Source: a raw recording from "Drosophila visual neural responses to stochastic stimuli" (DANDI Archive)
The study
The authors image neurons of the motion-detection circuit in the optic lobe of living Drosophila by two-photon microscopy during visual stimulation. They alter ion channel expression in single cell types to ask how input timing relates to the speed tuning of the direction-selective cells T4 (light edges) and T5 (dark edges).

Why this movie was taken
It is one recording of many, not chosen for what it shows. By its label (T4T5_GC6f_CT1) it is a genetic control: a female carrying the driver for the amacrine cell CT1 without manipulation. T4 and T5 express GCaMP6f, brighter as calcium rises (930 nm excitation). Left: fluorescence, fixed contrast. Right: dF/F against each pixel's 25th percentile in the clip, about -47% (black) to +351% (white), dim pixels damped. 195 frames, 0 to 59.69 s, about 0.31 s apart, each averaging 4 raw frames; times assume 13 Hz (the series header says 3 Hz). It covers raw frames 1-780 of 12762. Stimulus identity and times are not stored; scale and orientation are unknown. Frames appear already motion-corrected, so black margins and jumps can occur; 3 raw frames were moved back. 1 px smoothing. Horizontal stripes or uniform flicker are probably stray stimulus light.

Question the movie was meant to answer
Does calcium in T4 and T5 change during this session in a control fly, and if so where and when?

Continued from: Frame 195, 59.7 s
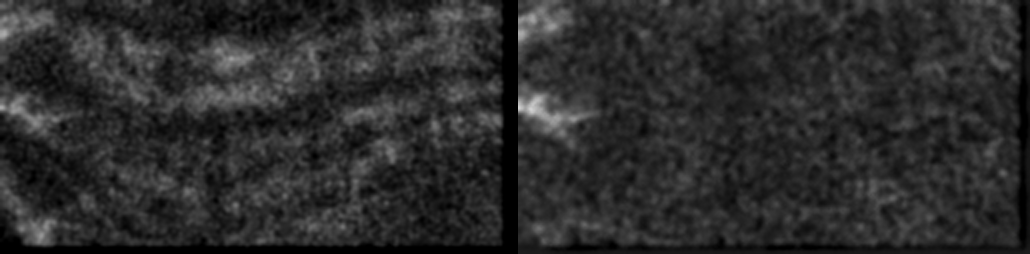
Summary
T4 and T5 convert differently timed inputs about light and dark edges into direction-selective calcium signals. From other work, CT1 probably supplies delayed inhibition to both. In this control, the neurites form curved bands, probably lobula plate layers, whose calcium mostly stayed near rest and was interrupted by short bursts in small groups of neurites.

Bursts began at one end of the uppermost band (0–3 s), moved to the opposite end at 7.7–11.4 s, then appeared in thin processes and band patches at 12.0–12.6 s and in an intense cluster at 12.9–13.2 s, during tissue movement. After a lull (13.8–24.3 s), the outer edge of the uppermost band responded at 24.6–28.3 s, peaking at 24.9 s. The strongest sequence ran from 32.3 to 35.4 s, when one cluster saturated dF/F and an axon joined it; scattered sites flared until 36.6 s. A second lull lasted from about 37 to 46 s, followed by local bursts at 46.5–47.7, 50.2–51.4, 51.4–54.2, 56.3–58.5 and from 59.4 s. Blurring at 3.1–3.4, 6.5 and 12.9–13.2 s was tissue movement.

An even glow over labelled and unlabelled tissue, probably stray display light, rose from about 8 s, held a plateau until about 21 s, fell, and repeated with a rise from about 34 s and a plateau until about 46 s, before rising again at 57 s. Both lulls fall mainly on its bright plateaus.

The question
Yes: calcium changes in the combined T4/T5 population, locally and for roughly one to four seconds at a time, mostly outside the bright plateaus. The clearest evidence is the cluster on the inner edge of the uppermost band at 33.5 s, the larger burst at 34.5–34.8 s, and its loss by 35.7 s while the band remains visible. The frames at 12.9–13.2 s are weaker evidence, because the bands blur.

The activity is probably visually driven. The glow has the same time course in three other control flies, and in the two of the same genotype the largest burst also comes at 34.5 s. Outside that burst the match between flies is loose, as expected if each image shows different columns. What the display showed is not stored, and T4 cannot be separated from T5. The clip covers only about 6% of the recording.

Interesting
First, the same neurites beyond one end of the uppermost band became active at 7.7, 32.3 and 56.3 s, and a lower patch followed about three seconds later at 10.8 and 59.4 s. This could mean that a repeated moving feature reaches neighbouring columns in turn. Confidence is fairly high that it is stimulus-locked, low on what the feature was; aligning the full recording to the stimulus record would test it.

Second, an axon and its terminal cluster were raised together at 34.8 s and faded together by 35.7 s, and a labelled strip at the deep corner rose with them, as a similar strip did in two other flies. This could be activity in dendritic or cell-body regions and axons of the same cells. Confidence is moderate; sparse labelling with fast volumetric imaging would test it.

Third, responses occupied different depths of the uppermost band: the outer edge at 25–28 s, as the light fell, and the inner edge at 33.5 s, as it was about to rise, and again at 47 s. These could be sublayers or differently tuned subtypes. Confidence is low to moderate; subtype-specific drivers with light and dark edges moving in four directions would test it.

